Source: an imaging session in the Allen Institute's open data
# At the top of visual cortex, each kind of scene favours different cells, even darkness

In the last minute of this recording, after the experiment had ended, the screen in front of the mouse apparently went dark. Four neurons that had been all but silent through an hour of gratings, photographs and film came on, and each was active for about 40 seconds. Most of their neighbours fell quiet.

That accident is the extreme case of what these cells did all hour. In the uppermost excitatory cells of this mouse's primary visual cortex, about 2% of the population was visibly active at any moment, whether the screen showed a film or nothing. That share varied between 1% and 4%, but what changed most with the stimulus was which cells were active.

## The tissue and the experiment

Signals from the eye pass through the thalamus to primary visual cortex, arriving mainly in layer 4. Layer 4 drives the pyramidal cells of layers 2 and 3, which excite one another, recruit local inhibitory cells and project to higher visual areas. Above them lies layer 1, a mat of dendrites and axons that carries feedback from other cortical areas and input from higher thalamic nuclei.

This session, from the Allen Institute's V1 Deep Dive, sampled the border where layer 1 gives way to layer 2, at nominal depths of 50 to 130 micrometres. Cells near this border are known to be hard to drive. In anaesthetised mice, O'Herron and colleagues (eNeuro, 2020) found that the share responding to gratings nearly doubles between upper layer 2 and layer 4, and their shallowest plane was at 150 micrometres.

The mouse was a 100-day-old female whose excitatory neurons made the calcium indicator GCaMP6s. Six planes, 16 micrometres apart, were each imaged six times a second. Of 367 cell outlines, about a quarter were repeat views of the same neuron, leaving 274 cells. Their number grew with depth, from 4 in the top plane to 95 in the bottom one. A cell is called active here when its signal exceeds five times its noise, typically a 16% brightening. This probably catches bursts and misses many single spikes. A second measure, estimated firing, counts only the rises in the signal.

The mouse had no task. She saw drifting gratings, either filling the screen or confined to a patch, along with scattered light and dark spots, two sets of photographs, a two-minute film and five minutes of plain grey. She ran 55% of the time, typically at 25 cm/s, and also sat still for about a quarter of an hour.

The ordinary signs of visual cortex were present. Grating responses were half grown 0.4 seconds after onset, and 229 cells (84%) responded reliably to at least one stimulus. Spots revealed receptive fields in only about 20 cells, mostly near the screen centre, where the patch was placed.

## Each kind of stimulus recruits different cells

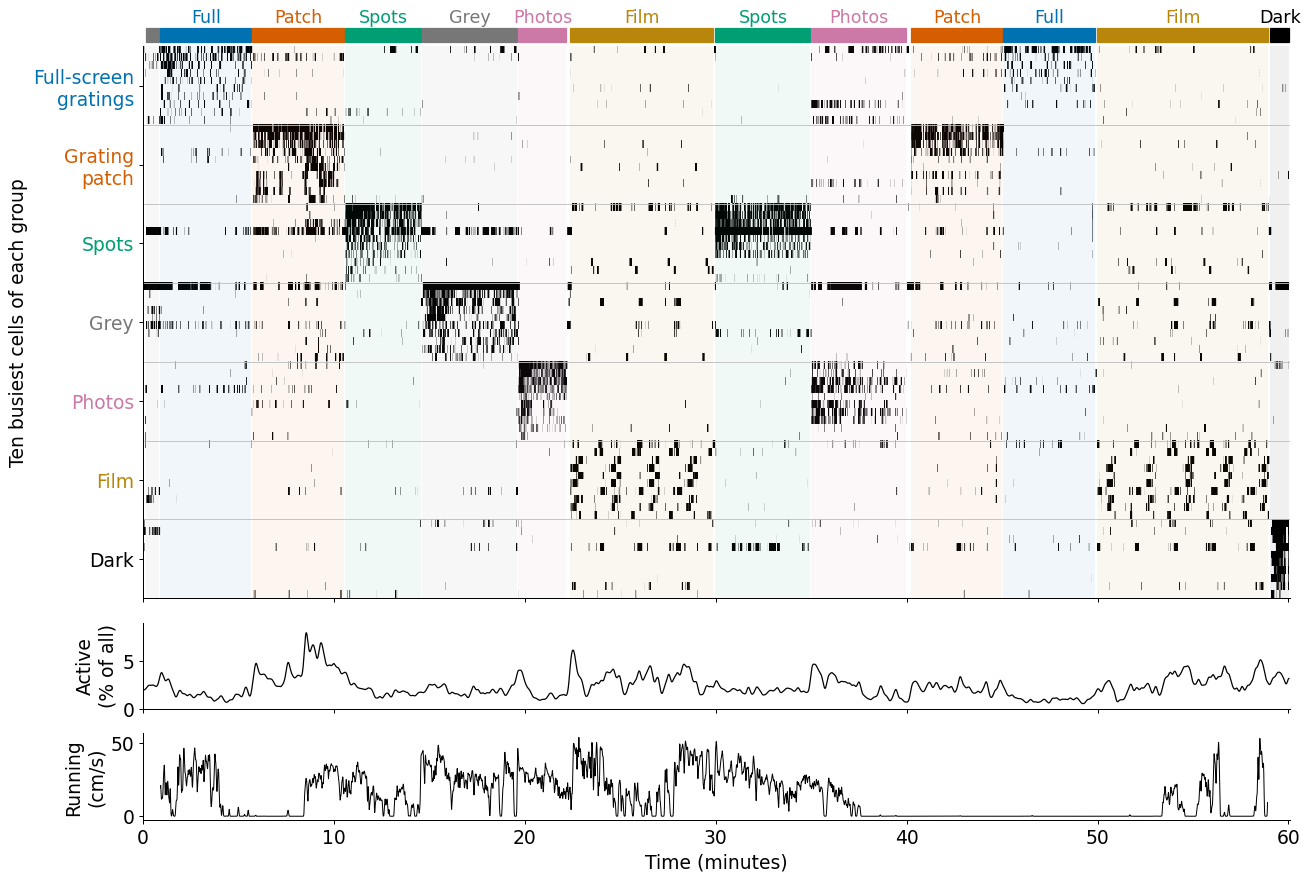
The figure follows the ten busiest cells of each group through the hour, with dark marks for activity. Cells were chosen on the first showing of each stimulus (for grey, the five-minute period), so later showings are an independent test.

At a typical moment six of the 274 cells were active. Block averages ranged from 1.0% to 4.3% of cells, and plain grey, at 2.0%, fell inside that range. Full-screen gratings kept fewer cells active than the blank screen did, although estimated firing was no lower. A handful of cells often dominated: four supplied half of all activity during the spots, and five did so on grey. The film spread the same share over about 36.

Four kinds of stimulus returned after 19 to 44 minutes, and their cells returned with them. The profile of activity across cells correlated between the two showings at 0.72 for full-screen gratings, 0.86 for the patch, 0.94 for spots and 0.92 for the film. Between these kinds it averaged less than 0.1. Of 195 appreciably active cells, 76% kept the same favourite among the four, against 35% by chance.

Slow drift cannot produce cells that leave and come back on cue. Nor does behaviour explain it, since the mouse ran for much of the first grating blocks and not at all in the second ones. Estimated firing kept the contrast, with average correlations of 0.77 and 0.17.

The groups were not exclusive cell types. Gratings drove 122 cells and the film 119, and 45 did both, somewhat fewer than the 53 expected if the two were unrelated. Grey, the first full-screen gratings and the second set of photographs correlated at 0.3 to 0.5 (0.8 in estimated firing), largely through one very busy cell. Cells with the same favourite were intermingled with the rest. Nor was the total fixed. When twelve photographs were looped 40 times, the active share fell from 4.1% in the first five loops to 1.3% in the last ten. Adaptation is the likely cause, although the mouse also slowed down.

An earlier Allen survey found that superficial cells are especially informative about the kind of stimulus on the screen (Esfahany and colleagues, eNeuro, 2018). The present cells may show why. The probable mechanism is a high threshold combined with shared inhibition, so that only the few cells best matched to the current input burst. Inhibitory cells were not recorded, so this is an interpretation.

## The cells of the blank screen are suppressed by pictures

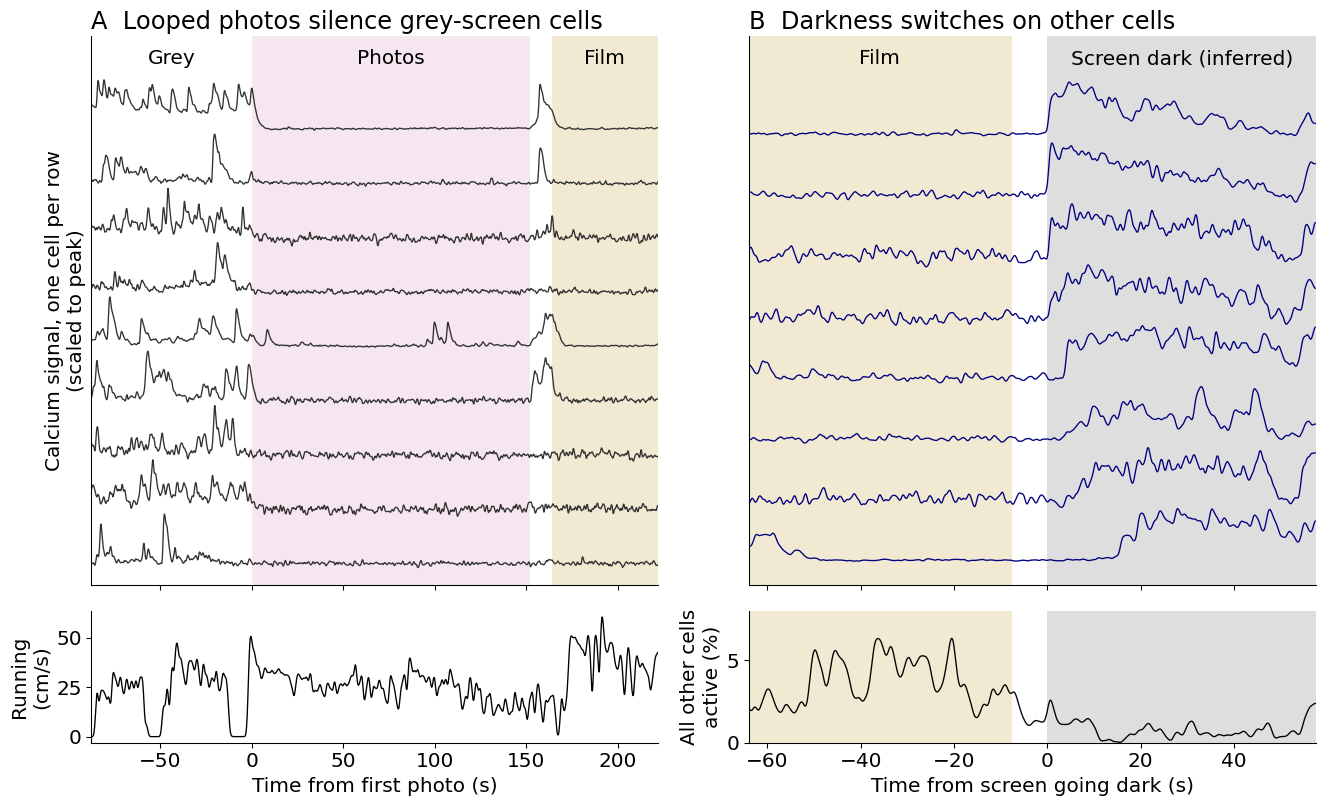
Activity on a grey screen is usually called spontaneous and treated as a common baseline. Here it belonged to particular cells (panel A shows nine). Thirteen cells that were active more than a tenth of the time in the first half of the grey period produced 84% of all activity in its second half.

While the mouse ran in front of grey, these cells were active 36% of the time. When the looped photographs began, that fell to 0.7%, and eleven of the thirteen went essentially silent. Average running speed was 25 cm/s in both periods. In the 12-second gap before the film, six of the cells came back and the group recovered to nearly 30%. The film pushed it down again to 3%. In a later gap, with the mouse at rest, it reached only 14%.

Other stimuli suppressed the group less completely, to between 6% and 14% during running. Some members had favourite moments in the film, and one was busier during the spots than on grey. About a dozen cells in the population dimmed when the grating patch appeared, but half of these were busier between patches than on steady grey and probably respond to the patch vanishing.

The simplest reading is that the grey-screen cells receive a steady drive and are inhibited when pictures excite their neighbours. They might instead inherit their behaviour from cells in the retina and thalamus that are known to be suppressed by contrast. Either way, a cell downstream that pooled them could learn that the scene is empty from the presence of spikes.

## Darkness has different cells again

The darkness is inferred, because the stimulus record had already ended. About eight seconds after the film, the background light in the images dropped within one frame. The pupil then widened by nearly half in two seconds and was lost by the tracker.

Nine cells were active for more than half of the remaining 57 seconds and supplied 77% of the activity (panel B shows eight). Four of them had each been active for about a second or less in the previous 59 minutes. No other minute switched on silent cells in this way. Only one of the nine was a grey-screen cell, so this circuit treated dark and grey as different scenes. The other cells were active 0.8% of the time, down from 3.6% in the last minute of the film. Yet the overall active share, 3.3%, was about as high as during the film.

The dark cells did not start together. Three came on within about half a second, and five others joined after roughly 1, 4, 6, 8 and 14 seconds. The earliest tended to fade as the later ones held on. A shift of focus would not give such staggered, fluctuating signals. Nor is this an artefact of removing background glow: the raw fluorescence of these cells rose by 15% to 103% while the background, which includes stray screen light, dimmed by 12%.

This happened once, and running was no longer being recorded, so a startle cannot be excluded. The first six seconds of the session also appear to have been dark. Four of the nine cells were active then, but the four otherwise silent ones were not. Those four may therefore signal a recent fall in light and not darkness as such. A guess is that the early cells are driven by the retina's OFF pathway, and the late ones emerge as the retina adapts or inhibition wanes. The episode also shows that a cell which looks unresponsive for an hour may just not have met its stimulus.

## A small grating and a large one reach different cells

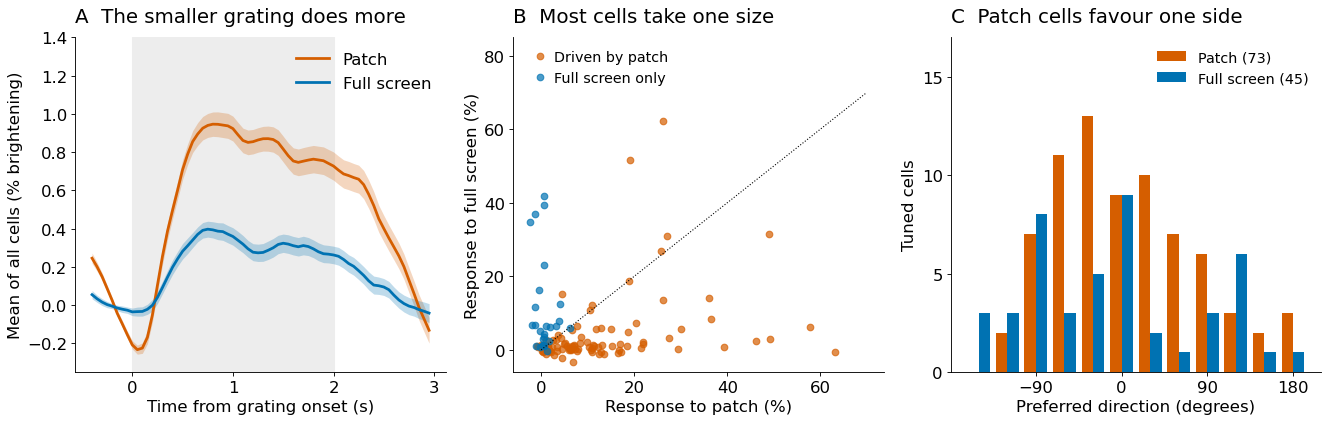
The patch drove 96 cells and the full screen only 54. Averaged over all cells, the response to the patch was 2.6 times as large (panel A), or 1.9 times with a lighter correction for background glow. The advantage held in the later blocks, when the mouse was still throughout.

In single cells the loss was severe. When its preferred grating filled the screen, the median patch-driven cell kept about a tenth of its response (up to a quarter on other measures), judged on trials not used to pick the preference. Three quarters lost more than half. This is surround suppression, which other work attributes partly to somatostatin interneurons that pool activity over a wide area of cortex (Adesnik and colleagues, Nature, 2012). Running did not clearly relieve it here, although running trials were few.

The large grating did more than turn the same cells down. Twenty-six cells responded only to the full screen, some of them strongly (panel B), and 38 of the 54 full-screen cells lost more than half their response with the patch. Their receptive fields may lie outside the patch, or they may need a wide stimulus. One patch position cannot separate these.

The patch cells also shared an unexpected bias (panel C). Of 73 tuned cells, 50 preferred motion within 60 degrees of the direction labelled zero, which by Allen convention is front to back. Only 10 preferred the corresponding opposite range, although other measures of the response put the ratio nearer two to one. The bias appeared in both blocks, including the one without running. Full-screen cells leaned the same way, 20 to 14. That is within chance, but on most measures the two sizes did not reliably differ.

Millman and colleagues (eLife, 2020) found a front-to-back bias in layer 2/3 pyramidal cells for faint gratings but not for strong ones. The gratings here were strong, at 80% contrast. Perhaps the bias is more marked at the very top of layer 2, or a small stimulus, like a faint one, recruits too little inhibition to hide it. A patch slightly off the receptive fields could also contribute.

## Cells mark brief moments of the film, and reading them takes a crowd

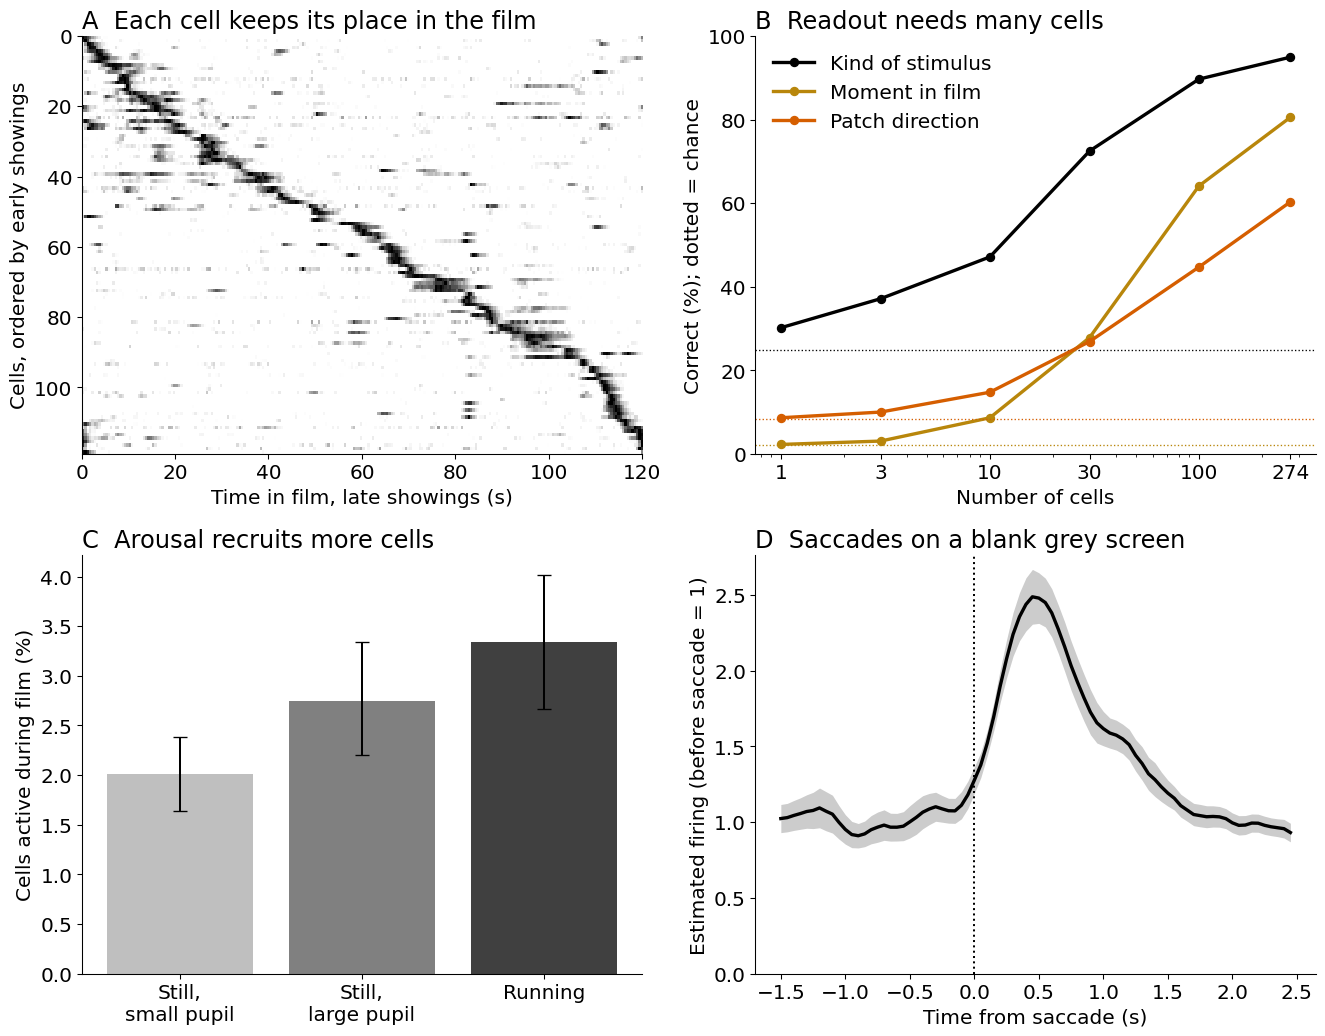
The film drove 119 cells (43%) in a pattern that repeated between early and late showings, with a correlation above 0.5. Fewer than one cell would pass by chance. The median such cell stayed above half its peak for only 5 of the 120 seconds, or about 2 in estimated firing, and together they covered nearly the whole film (panel A). The sequence most likely reflects the film passing through each cell's narrow preferences and needs no internal clock.

Because most cells are silent most of the time, small samples say little (panel B). A readout trained on early showings placed a moment from the late ones to within a second 9% of the time with 10 random cells. It reached 28% with 30 cells, 64% with 100 and 81% with all 274, where chance is 2%.

The direction of the patch, one of twelve, was read correctly on 27% of trials from 30 cells and 60% from all. The kind of stimulus was easier. Three seconds of activity identified it, out of four, 72% of the time from 30 cells and 95% from all. The film and direction curves were still rising at 274 cells. These are lower limits on what the tissue knows, since weak firing goes unseen.

## Arousal enlarges the active group

In each of six stimulus blocks that contained both running and rest, more cells were active during running, by factors of 1.2 to 2.5. Much of this did not require locomotion. At matched moments of the film, 2.0% of cells were active when the mouse sat with a small pupil, 2.7% when she sat with a large one, and 3.3% when she ran (panel C). Estimated firing, which includes a floor of noise, rose in the same order but only by 9% and 21%.

The film remained legible in the least aroused state. Its moments were identified 69% of the time when the pupil was smallest, against 87% during running. On the grey screen running added nothing, with 1.9% of cells active against 2.2% at rest, though rest there lasted only 22 seconds.

Running could be read from the whole population with 61% to 95% accuracy within a block, where chance is 50%. A readout trained on other kinds of stimulus averaged only 66%. It still ranked running above rest fairly well, but the dividing line moved with the stimulus.

All this fits the known action of acetylcholine and noradrenaline, which raise the responsiveness of visual cortex, partly by relieving inhibition. If most cells sit below threshold, a small push would show up as extra recruits. States came in long bouts, however, and most small-pupil time fell late in the session, so arousal and elapsed time are not fully separated.

## The eyes leave two marks

The mouse made 340 detectable saccades, about ten a minute while running and one a minute at rest. Even on the featureless grey screen, a saccade was followed by a doubling of the population's estimated firing, peaking about half a second later (panel D). The active share rose less, from 2.0% to 2.6%. The firing ratio was 2.1 over 42 saccades, and randomly shifted times never gave more than about 1.3. It was the same for saccades with little change in running speed, which argues against a jolt of the body as the cause.

Seven cells responded reliably on their own, and four of them belonged to the grey-screen group. Part of the so-called spontaneous activity was therefore tied to eye movements. Miura and Scanziani (Nature, 2022) showed that the pulvinar, a higher thalamic nucleus, sends visual cortex a non-visual signal at each saccade. Its axons run in layer 1, which makes it a plausible source. The edges of the screen also sweep across the retina, so a visual cause remains possible.

Where the eye came to rest mattered too. Two viewings of the same film moment gave population patterns that correlated at 0.75 when the eye was in nearly the same position. They correlated at 0.62 when the positions differed by more than a typical saccade. The drop persisted when the mouse was running both times, from 0.81 to 0.71.

By comparison, running in one viewing and resting in the other lowered the correlation only from 0.72 to 0.68. That difference vanished once gaze and pupil size, which mattered about equally, were taken into account. The likely reason gaze matters is that receptive fields move with the eye, so the same frame gives a cell a different piece of the picture. Some of what looks like unreliability in these cells is probably a faithful response to a shifted image.

## What this session adds

Sparse firing, surround suppression and the effects of arousal are established features of upper visual cortex. This session shows how far the division of labour can go at the very top of layer 2. Grey, darkness, spots, small gratings and large gratings were each dominated by a small and largely different set of cells, and the sets that could be retested came back up to 44 minutes later.

It is one site in one mouse. Cells were found through their activity, so wholly silent ones are missing and the true active share is probably lower still. Whether the grey-screen and dark cells keep their roles from day to day, and whether they project to targets of their own, is unknown.

